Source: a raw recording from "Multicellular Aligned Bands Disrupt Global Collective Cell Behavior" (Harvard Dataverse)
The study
The authors confine primary pig aortic valve interstitial cells to microcontact-printed circular collagen islands, nominally 400 µm across, on polyacrylamide gels of about 20 kPa, and study how the cells behave as a group. Separate experiments use time-lapse imaging or calcium depletion.

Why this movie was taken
It is one of many untreated islands imaged about daily, so that islands can be compared over culture time. Medium is DMEM with 10% FBS. Grey is 10x phase contrast, about 1 µm per pixel (inferred); there is no fluorescent marker. The cell type is inferred from the paper, as files are unlabelled. Four frames: culture day 1 (0.0 h, about 24 h after seeding), day 2 (27.5 h), day 3 (50.8 h) and day 4 (80.1 h). Per the paper, medium was changed every 48 h and a caspase dye (not shown) was added before imaging. The island was relocated and cropped at each visit, so position, focus and contrast vary; any black margin is outside the camera field. Each frame was divided by its smoothed background, then given one fixed contrast, so brightness is not quantitative. Single cells cannot be followed between frames.

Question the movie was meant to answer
How, if at all, do the coverage, shape and arrangement of cells on a confined circular island change over days in culture?

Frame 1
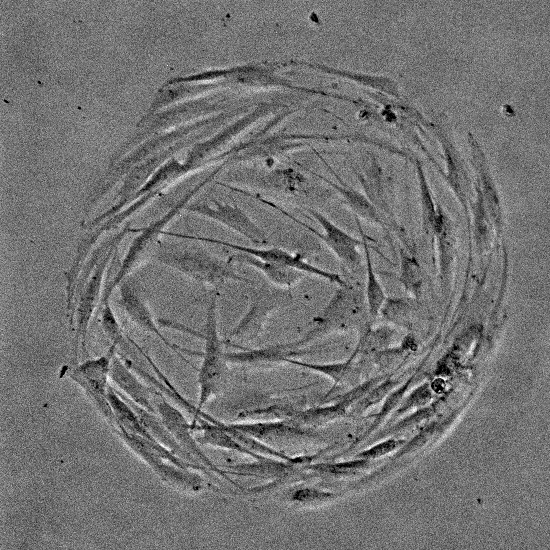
Aortic valve interstitial cells are the fibroblast-like cells that maintain the valve leaflet's collagen matrix. In culture, especially on stiff substrates with serum, many become myofibroblasts, building contractile actin stress fibres that pull through integrins on the matrix and, where cells adhere to each other, through cadherin junctions. Here the collagen disc supplies the adhesion and the surrounding bare gel supplies almost none, so the group must balance its own tension within a circular boundary. The series asks whether that balance, and with it coverage and alignment, holds over days as cells may divide, contract, detach or die.

About a day after seeding, the cells have already attached, spread and sensed the boundary. Those at the rim are long spindles lying along the circumference in overlapping bands, whereas those in the middle are sparser, point in several directions, extend thin processes and leave apparently open substrate between them. The surrounding gel carries only debris, so confinement is working. Rather straight edge stretches and a pointed corner on one flank suggest that rim cells pull taut between anchorage points, though patchy printing could do the same. A few rounded, dark-grained bodies near the rim are probably dying or poorly attached cells; phase contrast alone cannot tell.

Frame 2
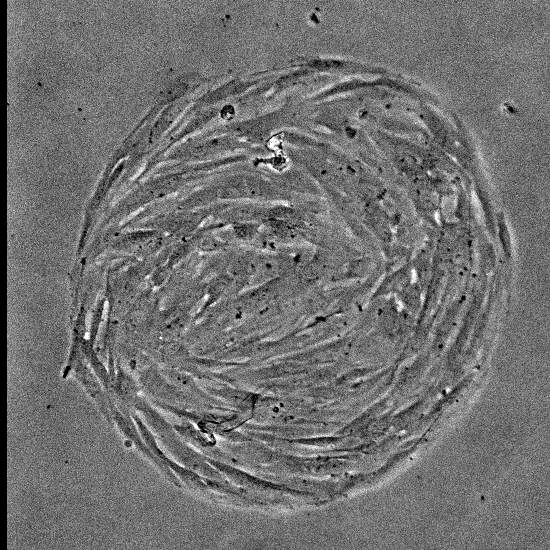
The cells have closed the open middle and become a crowded, nearly continuous sheet in about a day. Division in serum-rich medium probably supplied most of the new cells, with spreading and inward movement helping, but daily images cannot separate these. The isolated central spindles with long processes have given way to tightly packed cells sharing an oblique direction, while rim cells still follow the circumference. The central stream meets the rim bands at two sharp turns on opposite flanks, one about 150 µm from the centre near the pointed corner, the other only about 80 µm from it. Such a pair is expected when elongated cells align with neighbours inside a disc and cannot keep one direction everywhere.

The boundary has filled out only slightly: cells now occupy a step on one flank, but total area rises by just a few per cent and the outline is hardly rounder, so the growth went mainly into the middle. The pointed corner persists at the same spot, and rim cells now converge on it beside narrow bright slits, suggesting that they pull there. Debris stuck to the gel at the tip has moved no more than about 2 µm, so the movie does not yet show that pull. No large gap or retraction is visible, so adhesion still holds against contraction.

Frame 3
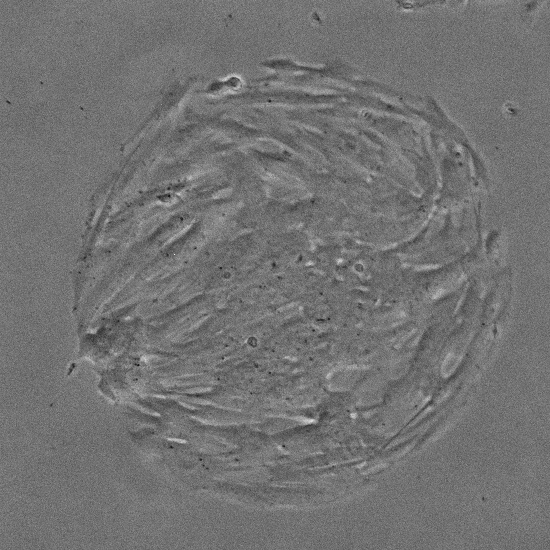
The sheet has begun to fail where cells converged on the pointed corner: they have let go of the tip and drawn into a dense, mottled knot just inside it, leaving a notch about 25 µm deep. The knot appears to be pulling. The debris that marked the tip has shifted about 6 µm inward and a second particle some 40 µm away about 3 µm, while debris far from the island moved mostly less than 2 µm. Because the gel is elastic, the likeliest reading is that cells still attached nearby drag its surface toward the knot, although a loose particle could also be tugged directly.

The interior has meanwhile become more uniformly aligned, and elongated cells run inward from the knot. The sharp turn on that flank is no longer distinct from the knot; the opposite one now lies much closer to the rim. Beside it the rim has pulled in by roughly 15 to 30 µm over a short stretch, and another rim stretch is stepped. So weakening is not confined to the corner, although coverage elsewhere stays nearly continuous.

Probably actomyosin tension exceeded local adhesion to collagen, and the released cells, still joined to neighbours, bunched up. Weak printing, local death or a disturbance during medium change could have started the break, and crowding could add to the clump. Daily images cannot show whether detachment or clumping came first.

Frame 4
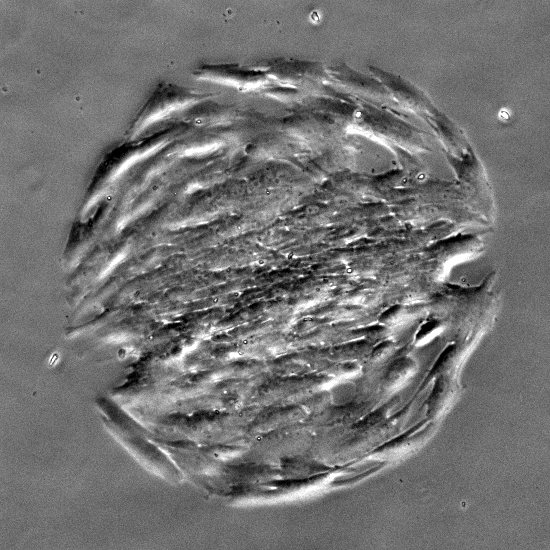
The sheet is now losing coverage at several sites, so the corner failure has become a wider loosening. The dense knot is gone, leaving a ragged notch cut to roughly 55 µm inside the former tip; its cells may have detached, died or been drawn inward. The debris beside it lies back at its original place within about 3 µm, as expected if the gel recoiled once the pull was lost. On the opposite flank, next to the stretch of rim that had drawn in, a second notch about 45 µm deep has opened with taut, curved edges. Slit-like gaps separate cells near the rim. A few smooth patches inside the sheet, bounded by curved edges and as featureless as bare gel, are probably further openings, though very thin cells could look similar.

The two main notches lie almost exactly at opposite ends of the central stream, whose cells now share one oblique direction across most of the island. The sharp turns are gone: the stream runs straight out to the rim at these two places, while rim bands survive mainly along its sides. Pull along aligned cells would then act nearly at right angles to the boundary there, and probably exceeds adhesion to collagen or neighbours. Weak printing, death or matrix loss could also contribute. The outline stays broadly circular, so most rim adhesions still hold. Stronger contrast may reflect focus, so it cannot show that the sheet thickened.

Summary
Valve interstitial cells on a collagen disc grip the matrix and their neighbours while probably pulling with actomyosin, so the sheet lasts only while adhesion balances tension. At 0 h, about a day after seeding, spindle cells lined the circumference around a sparse, disordered middle. By 27 h the middle had filled, probably mainly by division, and an oblique central stream met the circumferential rim bands at two sharp turns on opposite flanks. By 51 h (camera time; labelled 53 h) cells had withdrawn from a pointed rim corner into a dense knot, nearby debris had been drawn a few micrometres toward it, and the rim on the far flank had pulled in slightly. By 80 h the knot was gone, the debris was back in place, its notch was deeper, a second notch had opened at the other end of the stream, and slits and probable small openings separated cells. Most cells then shared the oblique direction and most of the rim held. Tension exceeding adhesion explains this well, and the debris shift and return fit a pull that was later lost, but force, division and death were not measured, so weak printing or cell death remain possible.

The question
For this island, coverage rose and then fell locally: the open middle at 0 h was nearly continuous at 27 h, one site had failed and others had weakened at 51 h, and two notches plus smaller gaps were present at 80 h. The outline filled out by only a few per cent by 27 h, with little change in roundness, then was notched while staying broadly circular. Arrangement went from a circumferential rim around a disordered middle, to a central stream with two sharp turns, to near-uniform alignment at 80 h with rim bands mainly along the stream's sides. The movie therefore answers the descriptive question clearly for one island. It cannot show causes or event order between visits, and changing contrast leaves thickness unknown. In two of three other untreated islands examined, gaps or frayed edges also appeared at both ends of an aligned stream; the third showed a shallow indentation where cells had converged. The pattern is therefore not unique to this island, but four islands do not establish how common it is.

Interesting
1. The sharp turns did not simply become notches. One lay about 80 µm from the centre at 27 h, far inside the later notch on its flank, and was nearer the rim at 51 h; neither was visible at 80 h. Alignment may therefore push such defects to the rim, leaving the stream to pull on the edge. In epithelia on soft substrates, defects have been linked to stress and hole formation (PMC13469578). Confidence is high that notches sit at the stream's ends, low on cause. Map orientation hourly in many islands, with traction microscopy or mild myosin inhibition.

2. The first clear failure began at a corner already visible at 0 h. An early irregularity in printing or adhesion may set where the sheet breaks. Confidence is moderate that the site matches, low on why. Label the collagen before seeding, and print islands with deliberate corners or gaps.

3. The dense knot at 51 h was gone by 80 h, and gel debris beside it moved inward about 6 µm and then returned. In other valve-cell cultures, contraction, aggregation and apoptosis contribute to calcific nodules (PMC10778193), so this may be a failed aggregate. Confidence is high that it disappeared, moderate that it pulled on the gel, and low on its fate. Beads in the gel, with hourly nuclear and caspase imaging, would separate detachment, death and dispersal.

